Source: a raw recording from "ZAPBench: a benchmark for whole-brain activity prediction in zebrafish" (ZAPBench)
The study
The authors imaged nearly the whole brain of one larval zebrafish at about one volume a second for two hours in a virtual reality setup, under nine visual conditions, to test how well future neural activity can be predicted.

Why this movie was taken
It is an excerpt of the flash condition, in which whole-field light and dark alternate about every 30 s for 10 min to probe responses to sudden light and dark. Here: bright from 0.0 s, dark from 16.5 s, bright from 46.6 s, dark from 76.8 s, bright from 106.9 s. Neurons of the 6-day larva carry the nuclear calcium sensor H2B-GCaMP7f (grey; brighter with activity). Light-sheet, one horizontal plane (36th of 72, 4 µm apart), head to the left, 0.812 µm per pixel; 150 frames over 136.2 s, starting 37.6 min into the session. Other windows show the same fish and plane: a later flash excerpt and a constant-darkness control. The volume was aligned, halved in resolution, blurred 0.6 px and shown at one fixed contrast (gamma 0.7), so brightness is not linear in fluorescence. Neurons outside this plane are not seen. The excerpt was not chosen for what it shows and may be uneventful.

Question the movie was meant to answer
Does neural activity in this plane change when the light level switches, and if so where, when and in which direction?

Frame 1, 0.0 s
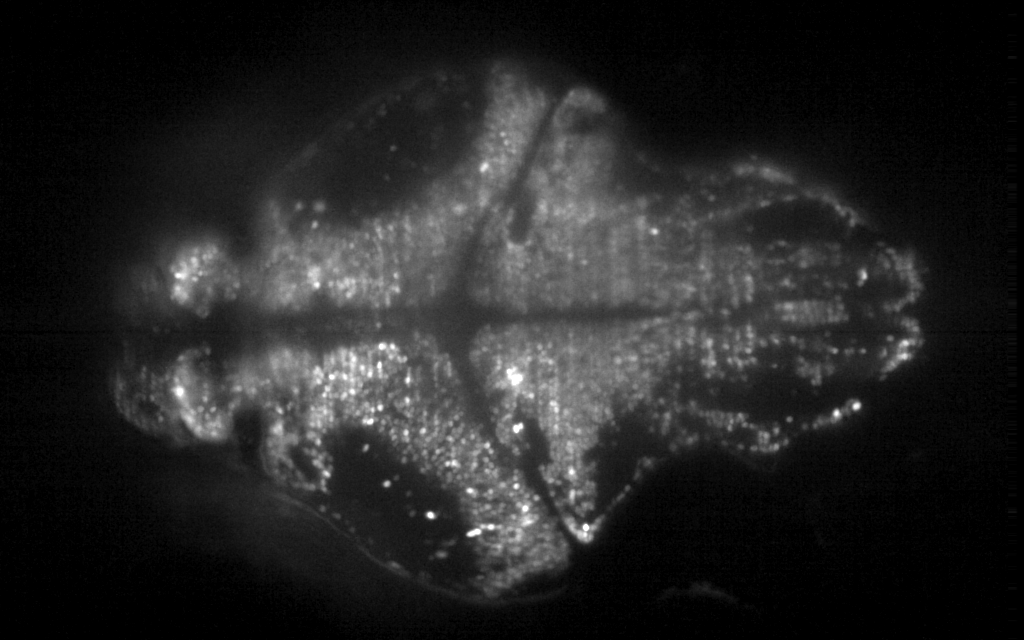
This is the brain of a living 6-day zebrafish larva, cut horizontally from forebrain to caudal hindbrain. Behind the forebrain sit two small rounded lobes, probably the habenulae. The optic tectum follows, its periventricular neurons packed around a dark neuropil, where retinal axons meet tectal dendrites and only scattered cell bodies lie. An oblique cleft separates it from the cerebellum and hindbrain, whose cell groups flank the midline and help drive movement.

Known from other work, retinal ON and OFF channels carry brightening and dimming to the tectum, pretectum and thalamus, and thalamic input carries luminance to the habenula. The light switches test which of these populations respond, in which direction, and whether they respond transiently or for as long as the light level lasts. Because H2B-GCaMP7f reports nuclear calcium, signals rise and fade over seconds, so individual spikes are not resolved.

The larva is in light, probably about 14 s into a bright phase given the 30 s alternation, so an onset response may already have faded. Bright nuclei stand out in the habenulae, tectum and a cluster beside the cerebellar cleft, but one frame cannot separate activity from strong expression. One side resolves single nuclei better, so left-right differences here are not evidence of asymmetric activity.

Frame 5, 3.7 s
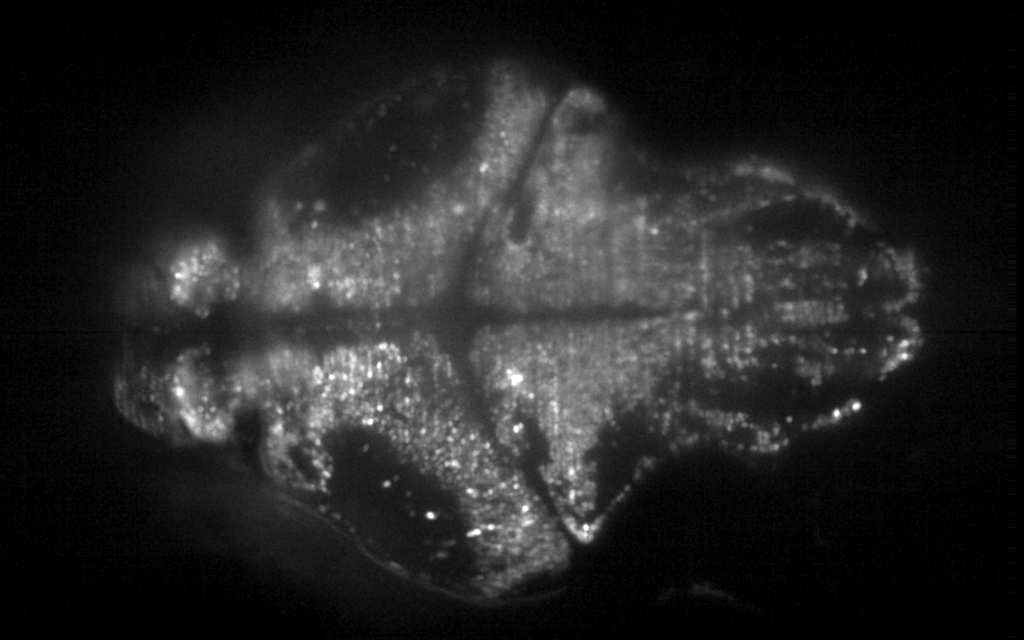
The tectum and the cluster behind the cerebellar cleft are already losing nuclear calcium slowly while the light stays on. By 3.7 s most resolved tectal nuclei and nearly all cells of that cluster are slightly dimmer, as is the rostral bright cell inside the tectal neuropil, while most other hindbrain and habenular nuclei hold their level or rise a little. Because regions differ, uniform bleaching or a shared depth shift does not explain the decline. No group of nuclei switches on abruptly, and the same tectal cells, habenular cells and cluster remain the brightest.

This is what would be expected if responses to the preceding light onset were still relaxing, with H2B-GCaMP7f's slow decay lengthening the tail, although spontaneous activity before the excerpt could leave the same trace. The persistent brightness of particular nuclei could reflect tonic firing or simply more indicator per cell. This stretch therefore serves as a gently falling light-adapted baseline against which the switch to dark at 16.5 s can be judged.

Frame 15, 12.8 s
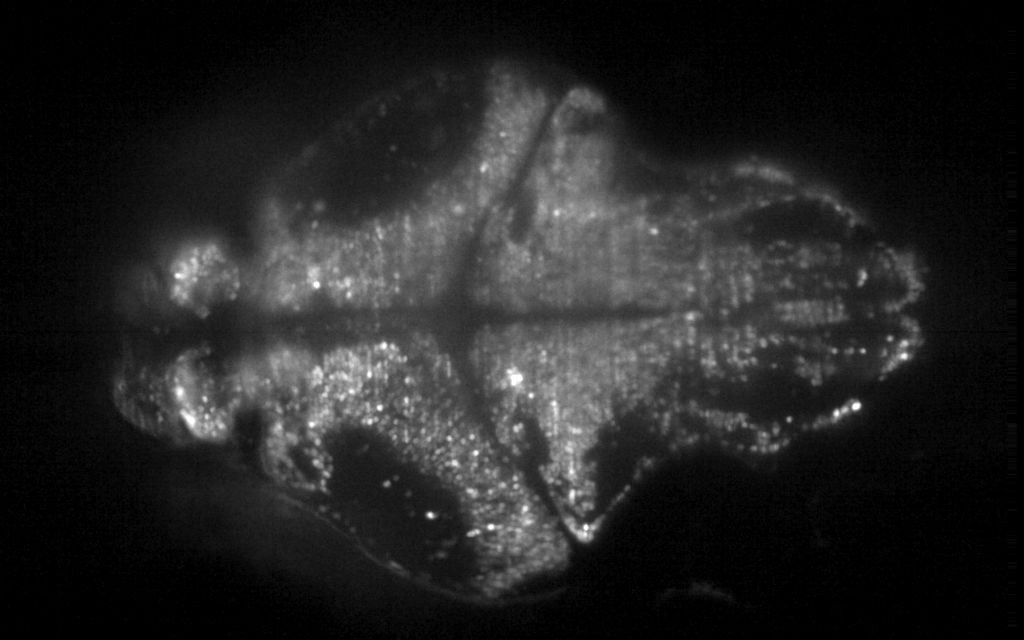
Many tectal neurons and the cluster behind the cerebellar cleft go on losing nuclear calcium while the light stays on, with no abrupt or brain-wide event. From 3.7 to 12.8 s the cluster, the small group lateral to it and many periventricular tectal nuclei fade gradually. The two bright cells inside the tectal neuropil dim as well, the more rostral one clearly, so tectal activity in light is relaxing rather than steady.

This probably reflects activity adapting after the preceding light onset or after a bout of spontaneous or motor activity, with slow clearance of nuclear calcium prolonging the decline. Other neurons gain calcium over the same seconds: two or three in the lateral cerebellar region, one at the caudal hindbrain edge, and a spot in the better-resolved habenula. Such opposite changes argue against uniform bleaching, although a slight depth change could still contribute. With the light unchanged, those rises are most simply spontaneous. The baseline before dark is therefore not flat.

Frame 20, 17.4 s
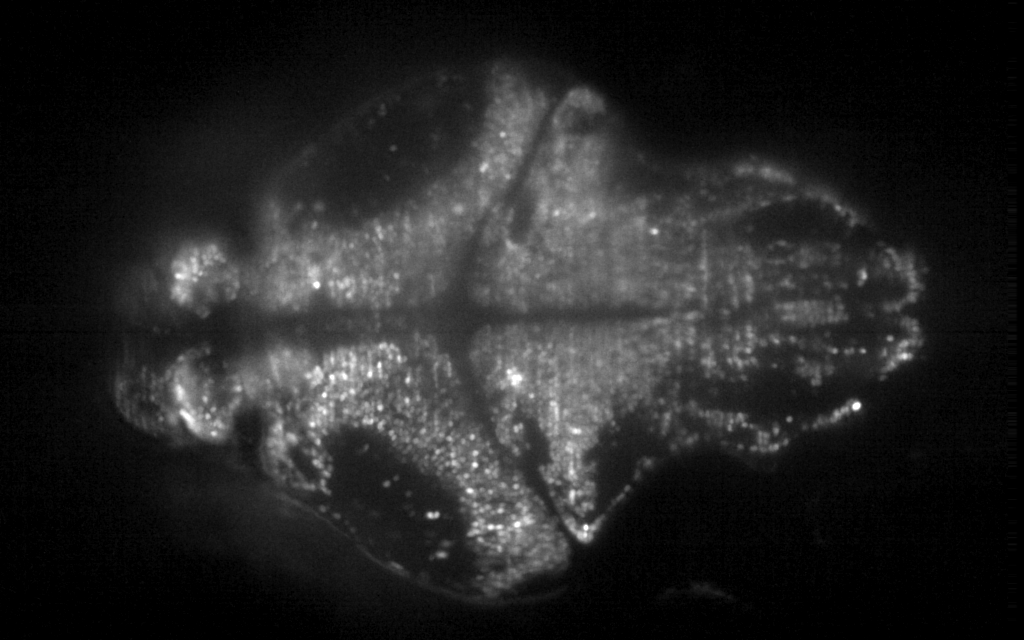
The tectum begins to respond to the loss of light. Its slow decline reverses in the volume taken at the switch, and by 17.4 s nuclear calcium has risen in scattered periventricular neurons of the caudolateral tectum. The rise is clearest in the better-resolved lobe, with a smaller one in the opposite lobe, so the response is probably bilateral. Inside the neuropil, a dim nucleus lights up just caudal to the already bright one, which itself starts to dim, and a large cell near the caudal border begins to climb. Opposite changes in two touching cells argue against tissue shift.

The tissue just in front of the tectum on the better-resolved side, probably pretectum, gains calcium in the same two volumes. In other work OFF-responsive retinal axons reach both areas, so shared retinal OFF input is the simplest reading. Only two volumes follow the switch, so a spontaneous event is not excluded, nor is the response's duration known.

The cluster behind the cerebellar cleft pauses in its slow decline. The habenulae show at most a slight rise, although one better-resolved habenular cell brightened from 15.5-16.5 s.

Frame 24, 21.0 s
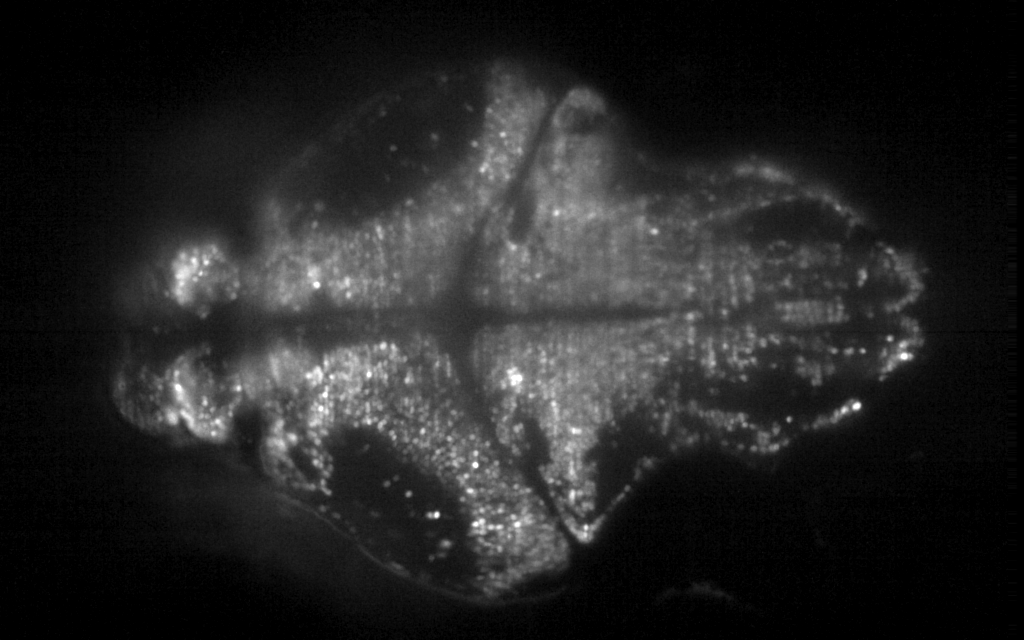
The dark response spreads from the tectum to the habenulae and tissue in front of the tectum, and splits into brief and longer-lasting parts. Caudolateral periventricular neurons that rose at 17.4 s stay bright to about 19-20 s, then many weaken by 21.0 s. In the neuropil pair, the recruited caudal cell stays bright while its rostral partner, bright in light, keeps dimming. One periventricular nucleus midway along the band also stays bright, as does the probable pretectal patch. This suggests a transient OFF burst alongside sustained OFF activity; slow indicator decay means some firing stopped before the signal fell.

The less-resolved habenula brightens along its outer, forward part from about 18 s and plateaus by 20 s. The better-resolved one gains signal more patchily, with adjacent forebrain tissue, while its caudal streak weakens. In other work, light ON and OFF both excite the habenula through an anterior thalamic nucleus (PMC5670518), so luminance input is the likely cause, though one switch cannot exclude spontaneous activity. A nucleus at the caudal hindbrain edge also brightens, too isolated to tie to darkness.

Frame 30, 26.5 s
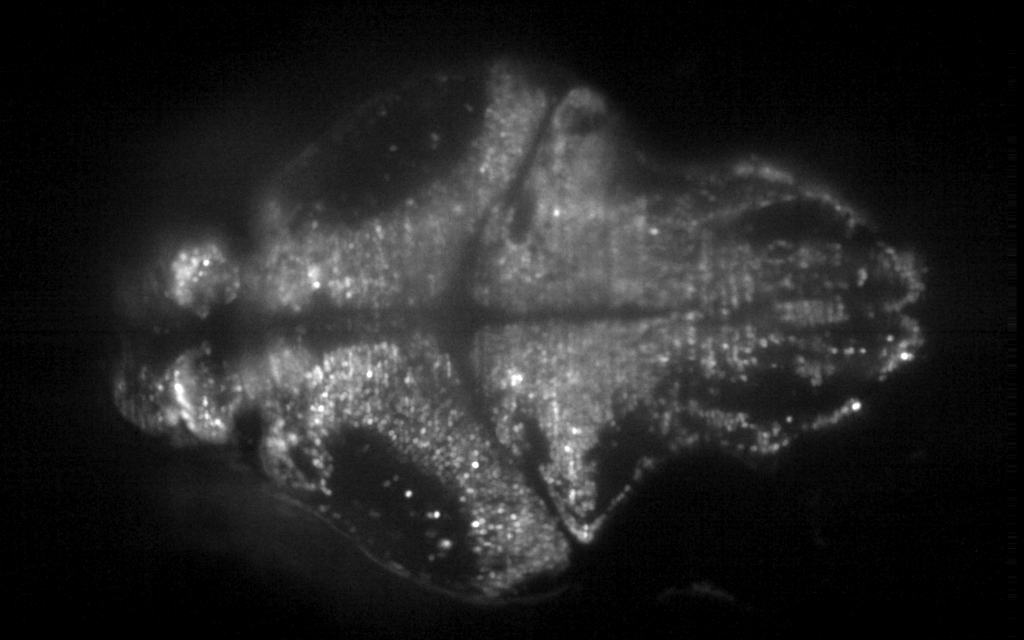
About 10 s into darkness, the tectum's caudolateral OFF burst has mostly relaxed, leaving a sparser set of cells active. Many caudolateral periventricular neurons keep losing nuclear calcium, although a few stay bright, as does the nucleus midway along the band. In the neuropil pair, the caudal cell recruited at dark stays bright and only begins to fade, while its rostral partner sinks toward background. Two other neuropil cells climb through the interval: a central one, rising since about 18-19 s and among the brightest by 26.5 s, and the large cell near the caudal border, climbing since the switch. Their start within seconds of dark favours slow or recurrent OFF drive, though spontaneous firing remains possible. The probable pretectal patch holds its raised level, so part of the dark response is sustained.

The habenulae partly reverse. The less-resolved one plateaus to about 23 s and then loses signal, which fits a transient response to the switch, while the bright streak in the better-resolved one strengthens. The cluster behind the cerebellar cleft resumes its decline, and its counterpart across the midline starts to brighten.

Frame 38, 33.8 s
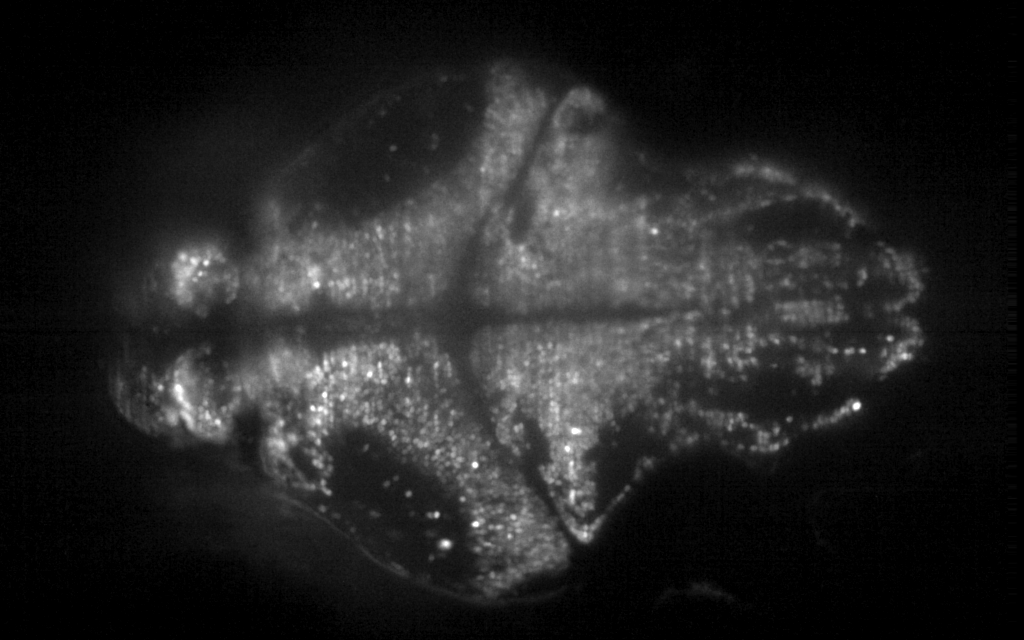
In continued darkness the tectum keeps a sustained OFF component while other activity passes between individual cells. In the better-resolved lobe, the large neuropil cell near the caudal border, climbing since the light went off, nears its peak. A caudolateral periventricular neuron, the one midway along the band, and the probable pretectal patch all stay well above their level in light. Meanwhile the central neuropil cell that peaked near 27 s and the caudal cell of the pair fade. A long-lasting dark signal in some cells therefore coexists with decaying or spontaneous activity in others.

The cluster behind the cerebellar cleft drops sharply between 27.4 and 29.3 s and keeps falling, while several cells of its counterpart across the midline brighten. A pair of neurons in the lateral cerebellar region, rising since about 21-24 s, stays bright. These opposite changes argue against bleaching. A left-right shift in motor drive is possible, but behaviour is not shown. The isolated caudal hindbrain nucleus also fades, so its rise was temporary. The habenulae lose a little signal.

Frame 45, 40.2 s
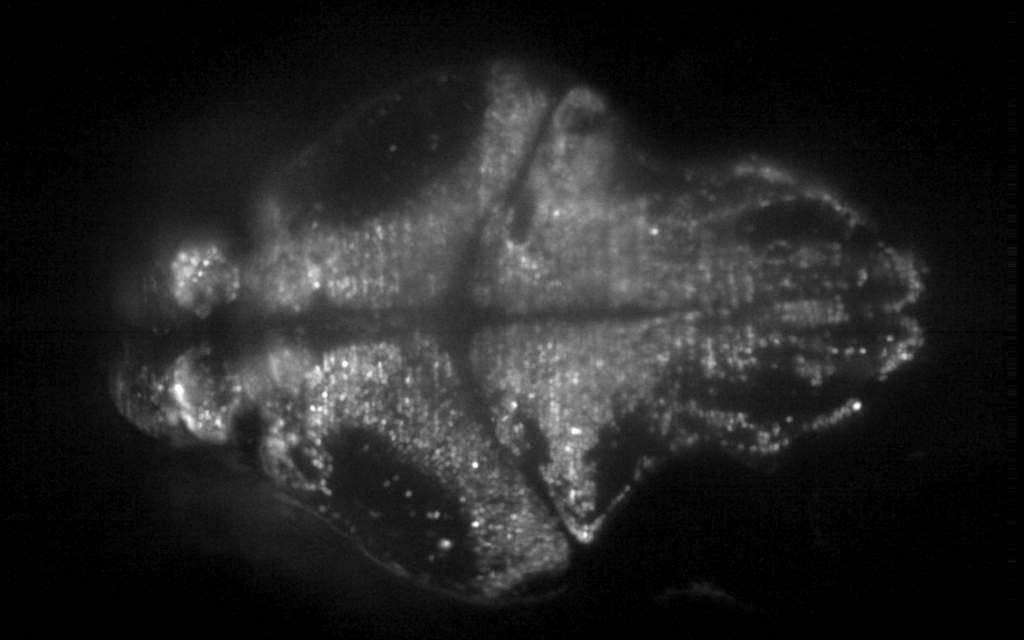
Late in the dark phase, the tectum's OFF activity runs down while individual hindbrain neurons still fire. The clearest event is in the hindbrain: a neuron just behind the cerebellar cleft, on the better-resolved side, brightens by 36.6 s, peaks near 38 s and is already weaker by 40.2 s. Because most neighbours change little, it probably fired a brief burst whose calcium signal is now decaying. The cluster nearby sinks to its lowest level so far, and its counterpart across the midline stays raised. One cell of the lateral pair that was bright earlier in darkness loses much of its nuclear calcium, so its activity was not fixed by the dark.

In the tectum, caudolateral periventricular neurons as a group keep losing signal. The caudal cell of the neuropil pair and the large cell near the caudal border dim too, though the latter is still far brighter than it was in light. Slow indicator decay and adapting OFF drive would both look like this. The habenulae show no coordinated change. The light onset at 46.6 s will therefore meet a declining baseline.

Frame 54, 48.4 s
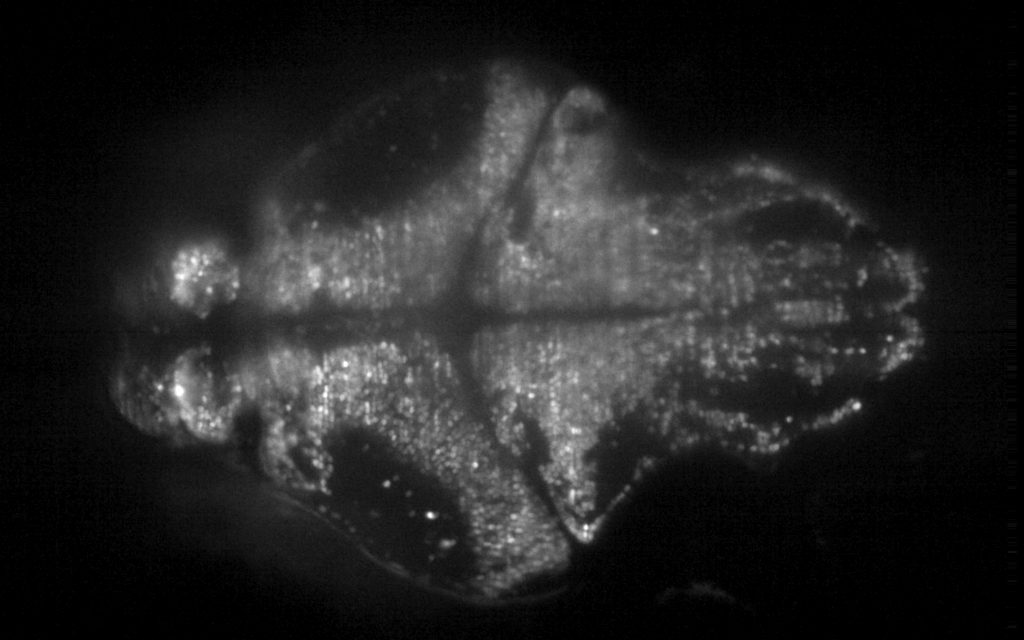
The tectum now answers the return of light, mostly with cells other than those of the OFF burst. By 47.5 s, about 1 s after light onset, two nuclei in the better-resolved neuropil gain calcium sharply: the rostral cell of the side-by-side pair and one more rostral. Both stay bright at 48.4 s. Scattered periventricular neurons also brighten, some of them in the same caudolateral region that held the OFF burst, so ON and OFF cells are intermingled there. The large neuropil cell near the caudal border, the other cell of the pair and a bright caudolateral neuron all weaken.

This mixture fits retinal ON input exciting one set of tectal neurons as OFF activity subsides or is inhibited. The paired cell is the one that was bright in the first light phase and faded in darkness, so it follows light.

The less-resolved habenula brightens by about as much as it did at the dark switch, which favours a response to luminance change in either direction. In the better-resolved one the caudal part of the streak dims. The hindbrain shows no coordinated rise.

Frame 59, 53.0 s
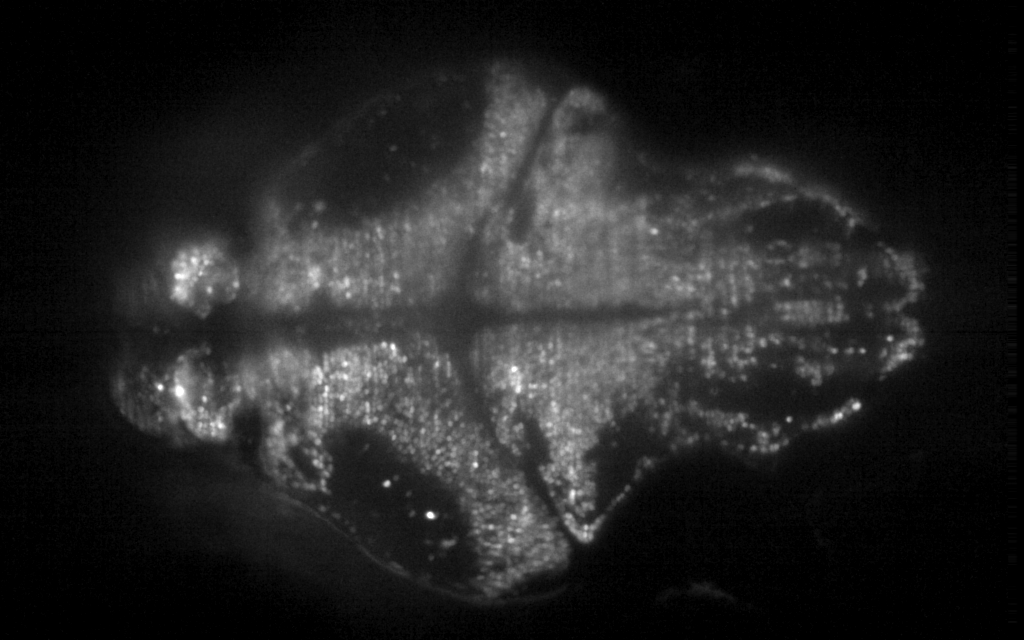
The anterior hindbrain becomes active on both sides of the midline, in different places, about 4-6 s after the light returned. On the better-resolved side, a compact group just behind the cerebellar cleft edges up by 51.2 s and climbs sharply by 53.0 s. It lies where the cluster that faded through the first light and dark phases sat. The matching cluster across the midline dims. Farther caudal on that opposite side, cells of the anterior hindbrain, then a row of neurons in the middle hindbrain, brighten from 51.2 s to a peak at 53.0 s.

This delay is long for a direct luminance volley, given the tectum's one-second response. Crossed, near-simultaneous hindbrain activity would fit a turn or swim bout, or drive that builds after light onset, but behaviour is not shown.

In the tectal neuropil, both light-responsive cells keep gaining calcium, and a few periventricular neurons near the midline strengthen, while the large caudal cell fades. A forward spot beside the better-resolved habenula, which had also risen in darkness, climbs from 48-49 s, so it may respond to either change.

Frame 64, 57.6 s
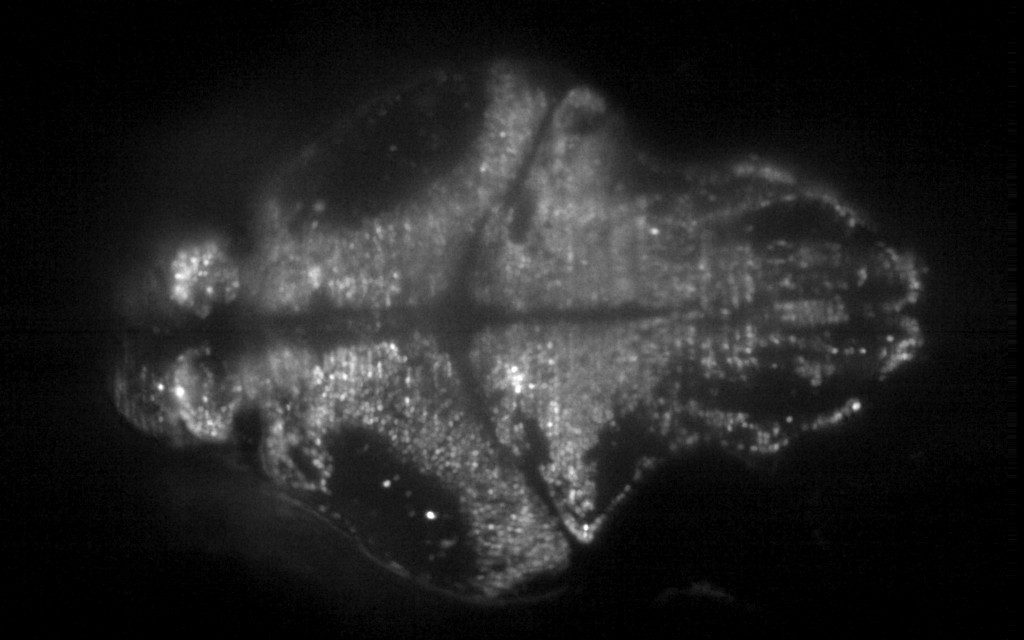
The hindbrain group behind the cerebellar cleft sustains its one-sided activity while the response across the midline fades. The group's neurons gain more nuclear calcium, the active patch fills in, and it remains bright to 57.6 s with little decay. That plateau suggests firing continued beyond one brief burst, though slow H2B-GCaMP7f decay must prolong it. On the opposite side, the row of middle hindbrain neurons that peaked at 53.0 s is nearly back to baseline, and the cells matching the group keep dimming. In other work, an anterior hindbrain circuit in rhombomeres 2-3 that biases turning holds one side active for seconds while the other is quiet (PMC4841782). This group could belong to it, but its identity and the fish's behaviour are not shown, and uneven resolution weakens the left-right comparison. A cell at the lateral tip of the same region, raised since about light onset, brightens further.

In the tectum, the two neuropil neurons excited at light onset stay bright about 11 s into light, so they outlast most of the OFF burst. Some periventricular neurons dim slightly, while the habenulae show no coordinated change.

